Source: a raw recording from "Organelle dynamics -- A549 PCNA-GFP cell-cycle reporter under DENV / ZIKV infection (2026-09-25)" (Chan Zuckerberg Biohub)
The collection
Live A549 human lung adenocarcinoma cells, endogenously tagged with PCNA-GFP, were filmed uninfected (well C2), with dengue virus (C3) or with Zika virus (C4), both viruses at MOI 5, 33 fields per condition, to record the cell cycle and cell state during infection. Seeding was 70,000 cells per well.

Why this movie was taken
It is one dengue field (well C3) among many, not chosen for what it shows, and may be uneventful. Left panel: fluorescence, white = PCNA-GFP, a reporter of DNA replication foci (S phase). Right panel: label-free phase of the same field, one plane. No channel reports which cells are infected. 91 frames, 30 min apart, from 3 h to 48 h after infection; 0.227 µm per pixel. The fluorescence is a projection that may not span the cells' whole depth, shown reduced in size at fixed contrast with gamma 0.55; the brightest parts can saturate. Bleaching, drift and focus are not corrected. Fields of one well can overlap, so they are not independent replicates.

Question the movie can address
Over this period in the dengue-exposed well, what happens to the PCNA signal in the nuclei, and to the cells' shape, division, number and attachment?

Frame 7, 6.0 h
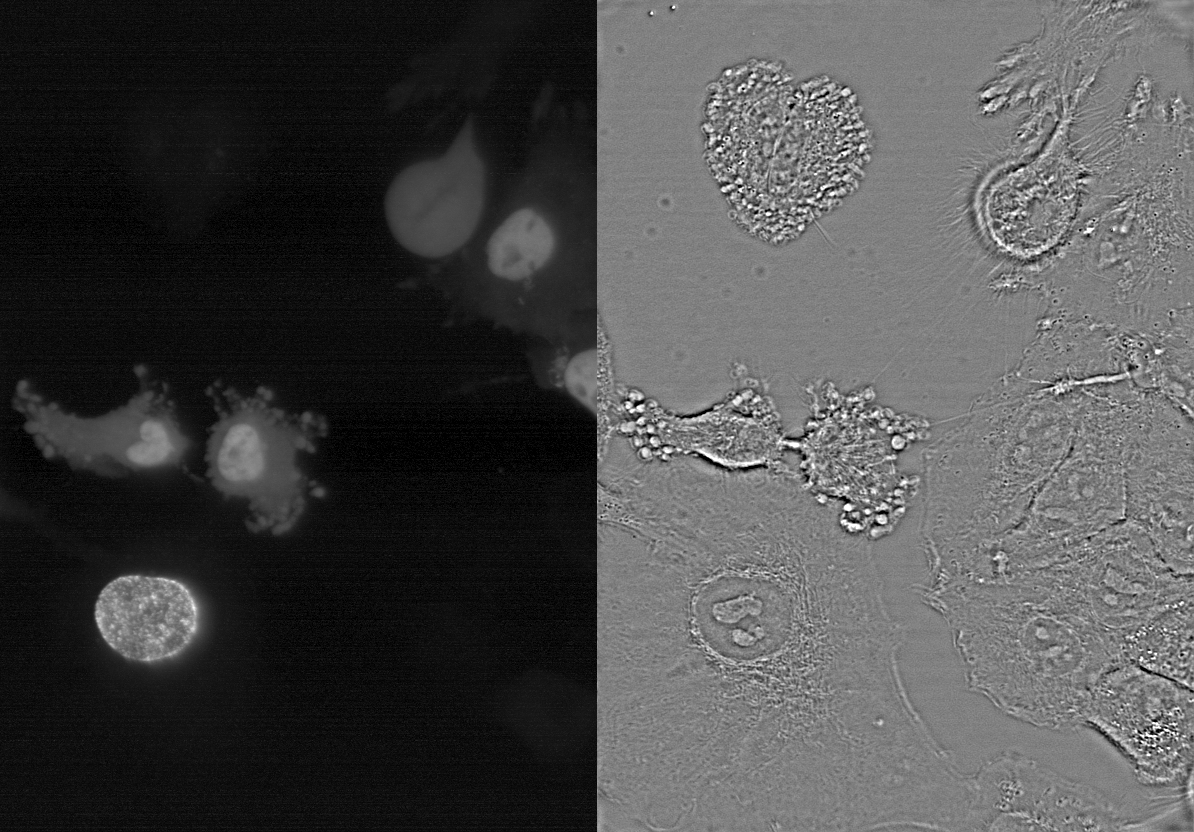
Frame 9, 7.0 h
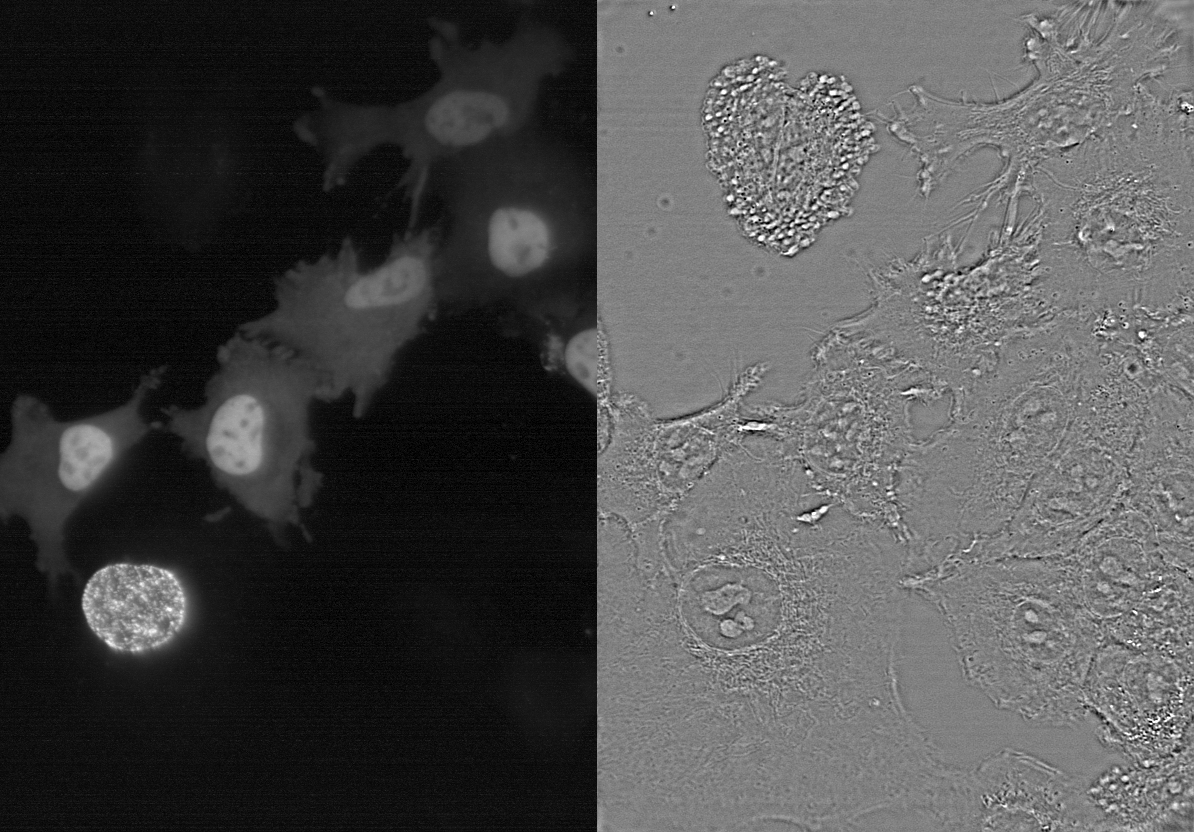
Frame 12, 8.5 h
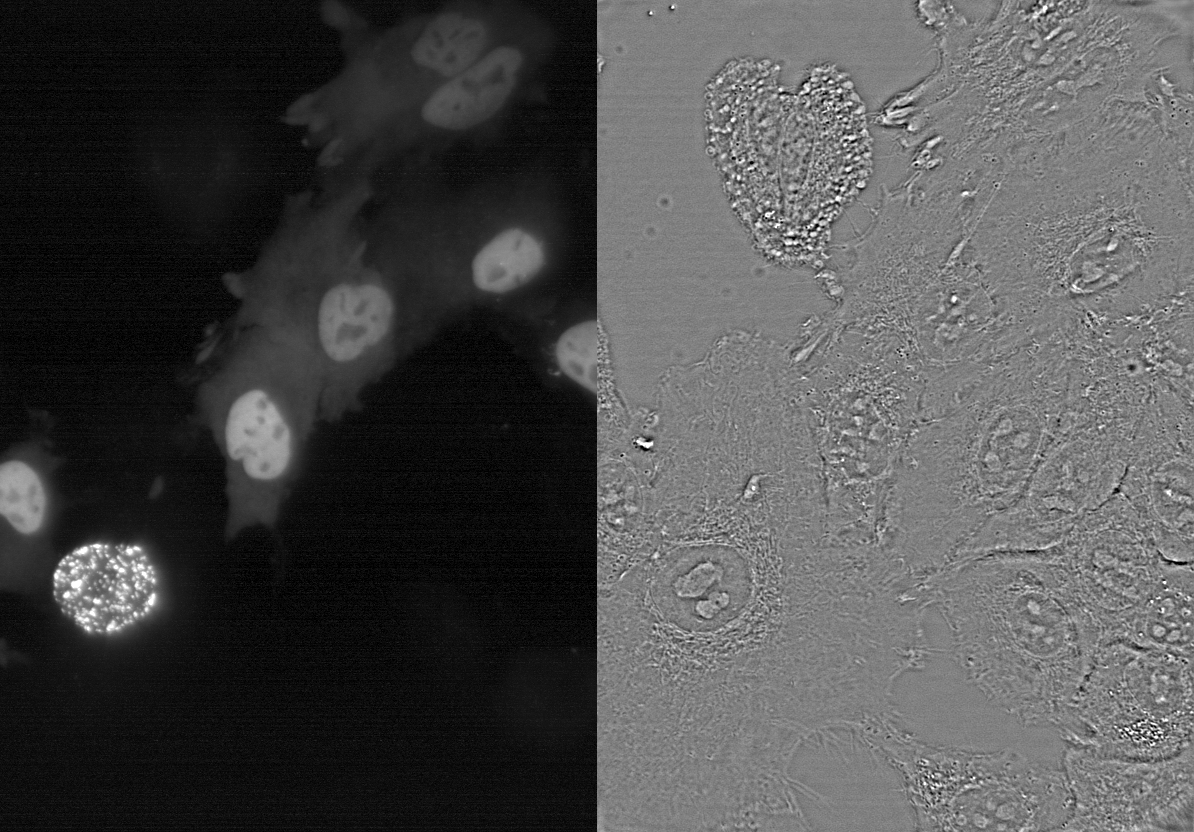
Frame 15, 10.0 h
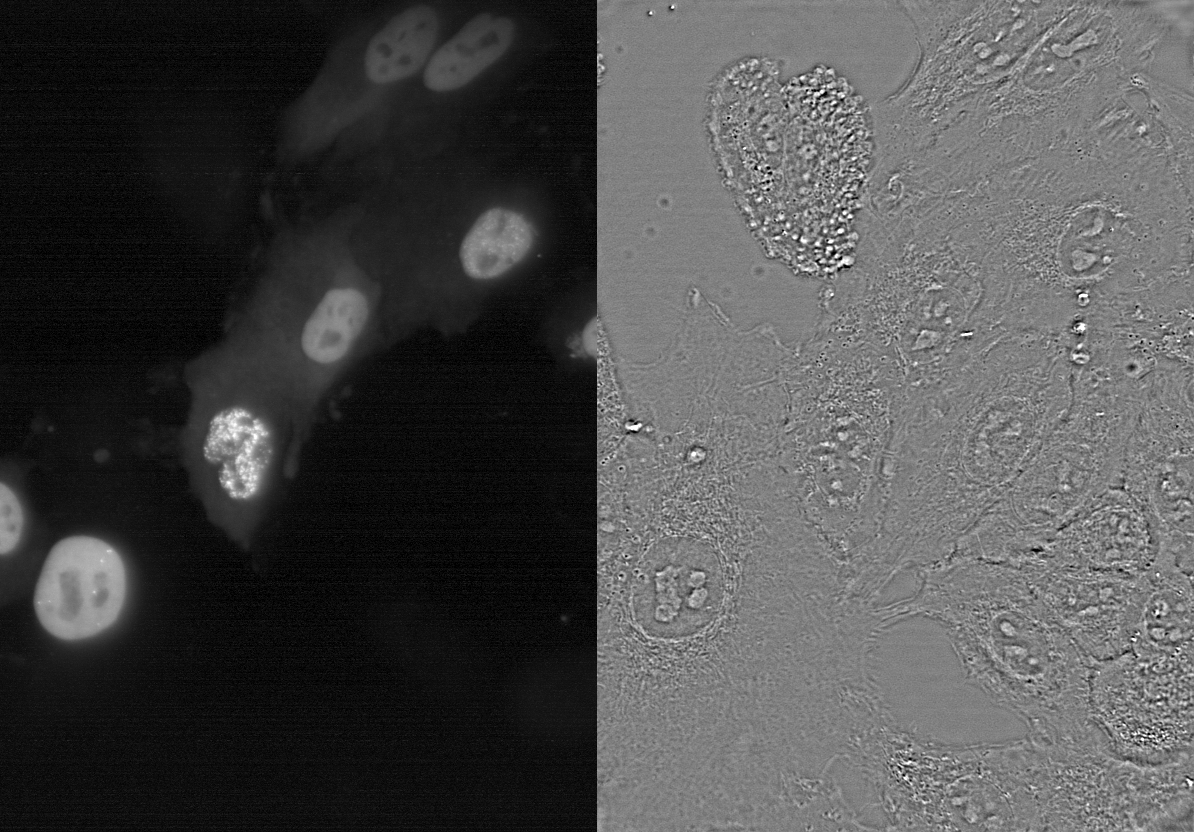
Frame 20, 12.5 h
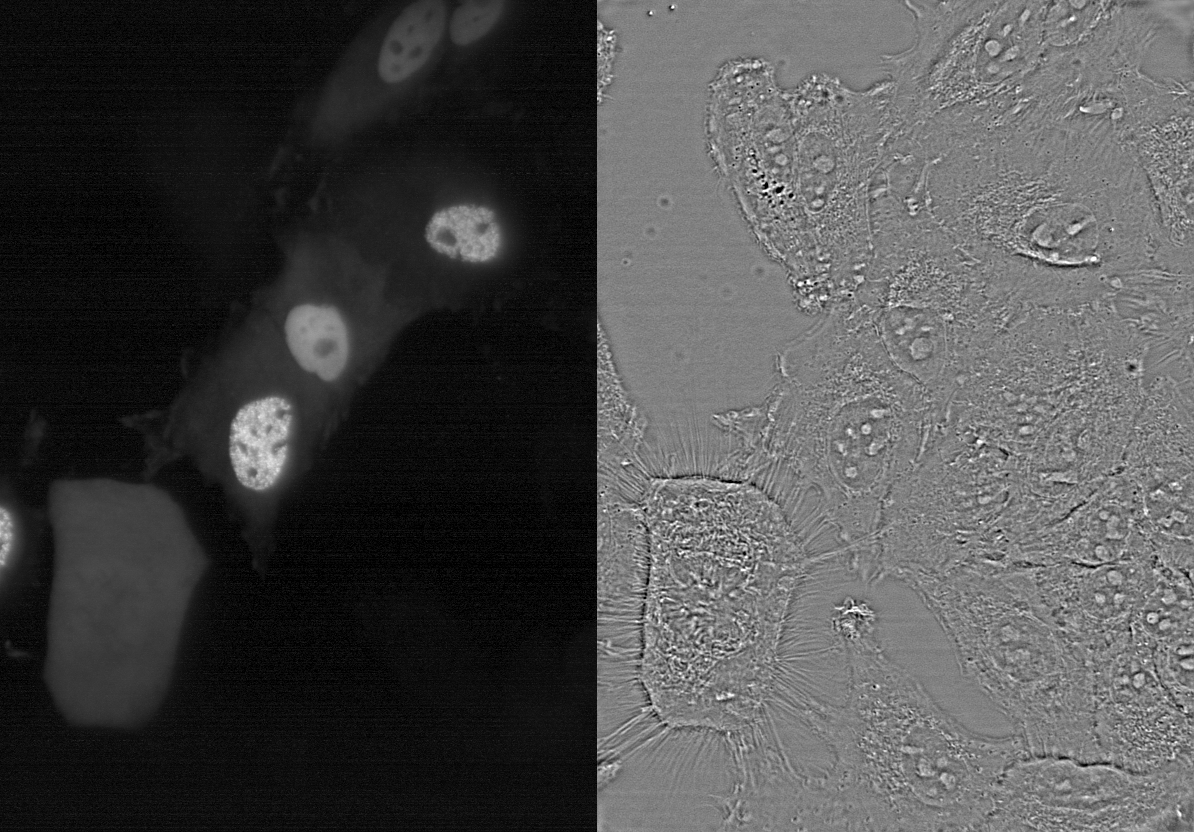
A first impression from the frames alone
Cells that finish S phase early divide within hours; those that finish after about 27 h do not divide while in view, including a third cell not counted in the notes. In the frames, the two labelled cells whose foci disperse by 4.5 h and 9.5 h are in mitosis by 5.5 h and 12.5 h. The central cell holds diffuse PCNA in an intact nucleus from 27 to 48 h. Its probable sister stays undivided from 30.5 h until it leaves view. The edge nucleus that still has foci at 37.5-39 h turns diffuse by 40 h and lies undivided beside the central nucleus until at least 46 h. The summary counted only two stalls. The change depends on when S phase ended, and GFP-poor neighbours still divide at 38-44.5 h, so mitosis is not blocked throughout the field. G2 arrest is an inference, because diffuse PCNA does not prove G2. One uninfected cell also held this state for a long time.

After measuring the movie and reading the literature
Dengue-exposed cells copy DNA, then often fail to divide
In four fields of one dengue-exposed well, all six lung cells that finished copying their DNA by 14 hours divided within 4 hours, but eight of nine that stopped copying after 18 hours were not seen to divide, whereas all ten such late cells in two uninfected fields divided within 5 hours; which cells were infected is unknown.

What cannot be tested here comes first: no channel shows infection, DNA content, cyclins or translation, so 'infected' and 'G2' are inferences. There is one well per condition, scoring was unblinded, and the time split was chosen after looking.

PCNA makes bright foci during DNA replication and turns smooth afterwards; a healthy cell then divides within hours. The reader's pattern is present. In the main field two cells lost their foci at 3.5 and 9.5 h and were in mitosis at 5.5 and 12.5 h. The central cell lost its foci at 27 h and kept a sharp, smooth nucleus for 21 h. A lower-edge cell stayed undivided for about 8 h after 30.5 h, and the third, overlooked nucleus for about 7 h after 39.5 h; both are cut short by the field edge, and the sister relation is unproven.

It repeats in the three other dengue fields opened. Over four fields, 6 of 6 S exits by 14 h led to mitosis in 1-3.5 h, but only 1 of 9 after 18 h did. One of the eight failures died after 3.5 h and says little. The one late division, at 21 h after S exit at 18.5 h, shows that 27 h is not the cutoff. In two uninfected fields 15 of 15 scored exits divided within 5 h, including 10 of 10 after 18 h, some at 43-47 h. Culture age alone is a poor explanation; a well effect is not excluded. Missed frames or a partial-depth projection cannot hide these divisions, which would leave two nuclei.

Against a simple story: GFP-poor neighbours divided at 40-44 h, one uninfected nucleus stayed smooth until it died at about 41 h, and S was not uniformly slower: about 17.5-20 h in three dengue cells, 10.5 and 14.5 h in two, 10.5-17 h in uninfected cells.

The smooth state may not always be G2. In 3 of 8 stalled cells, foci dissolved and re-formed first, once only partially; 0 of 15 uninfected cells did so for more than one frame, though one dipped for a single frame. One dengue cell went smooth straight from mid-S foci.

The inference I prefer is an infection-linked block to mitosis from about 14-19 h. The timing resembles the eIF2alpha response reported in dengue-infected A549. A damage checkpoint or interferon remains possible; Zika caused no double-strand breaks in A549.

No paper accompanies the data. The nearest result opened is HIV-1 Vpr G2 arrest in live cells. What is left as new is the dengue setting, its dependence on when S ended and, less surely, the focus pauses. Needed next: all 99 fields, scored blind with censoring, infection stain, DNA content, EdU, cyclin B1 and p21.

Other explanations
1. Infection-triggered DNA-damage or p53/p21 G2 checkpoint (about 20%). For: a long G2-like state; A549 are p53 wild type (abstract). Against: Zika caused no DSB response in A549 at 24 h (PMC9606669); dengue was not tested there.
2. Replication stopped unfinished, so some 'G2' nuclei are stalled S nuclei (about 30% for at least some cells; compatible with the main explanation). For: 0115 upper falls from fine mid-S foci (0.52 at f32) to 0.18 at f34 after only about 10.5 h of S; 0276 lower-left fades gradually and shows weak foci again at f49-50, 8 h after its scored exit. Against: main central, main lower and 0211 lower-right show late-S foci.
3. Culture age, crowding, light or medium exhaustion (about 7%), including a plain well effect. Against: uninfected fields of the same age and imaging keep dividing. Not excluded: one well per condition.
4. Interferon or bystander signalling rather than productive infection (about 15%). Untested; dividing GFP-poor neighbours argue weakly against a well-wide factor.
5. Selection of bright GFP cells, or censoring (about 5%). Explains the 3.5 h case and limits the two main edge cells, not the 20-28.5 h cases.
6. Imaging (<3% for the missing division). A missed mitosis would leave two nuclei, and a single nucleus was followed; a 30-min gap or a partial-depth projection cannot hide that. For focus pauses the projection matters more, see novel case.

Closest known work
Nearest result opened: PMC3899331 (passages): live Fucci imaging of HIV-1 Vpr holding HeLa cells in G2. Same: virus-linked single-cell failure to enter mitosis. Different: virus, reporter, cell; no dependence on when S ended. What is left as new: dengue exposure, and a switch with the clock time of S exit.
PMC10653888 (passages): same A549 line, DENV4/ZIKV; eIF2alpha phosphorylation after 12 h, peak 24 h, DENV4 translation arrest via PKR. Similar timing; no cell-cycle measurement in the passages read.
PMC5464964 (passages): endogenous PCNA reporter; signal spread peaks at S end and gives the S/G2 call. Same method basis; no virus.
PMC9606669 (passages): Zika does not induce DSBs in A549; cites DNA-PK as an early dengue marker. No live cell cycle.
PMC9640912 (opened, no match for cell cycle, mitosis, division or A549): live dengue ER reporter.
Abstract only: PMC3887112 (parvovirus depletes cyclin B1 and blocks mitosis), PMC8874441 (vaccinia shifts the cycle), PMC3360651 (RSV matrix, A549 G1 arrest).

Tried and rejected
- Field-wide defocus and repeated frames as causes: rejected.
- General lengthening of S in dengue cells: not kept; 3 of 5 are long, 2 of 5 are not, and one uninfected cell took about 17 h.
- 'No late-S focus spike' as a numerical test of aborted S: rejected, because some uninfected cells that divided also peak at only 0.43-0.63.
- Merged or jumped automatic tracks (third main cell after f76; tracks after death) not used; mitosis and death read by eye.
- Uninfected edge nucleus (0083, right), diffuse from the first frame until death at about 41 h: S exit unseen, not scored, but it counts against virus specificity of a long diffuse state.
- 0115's paired nuclei, diffuse all movie: no S phase seen, not scored.
- Dengue daughters failing to enter S: seen by eye in 0276, not quantified, not claimed.

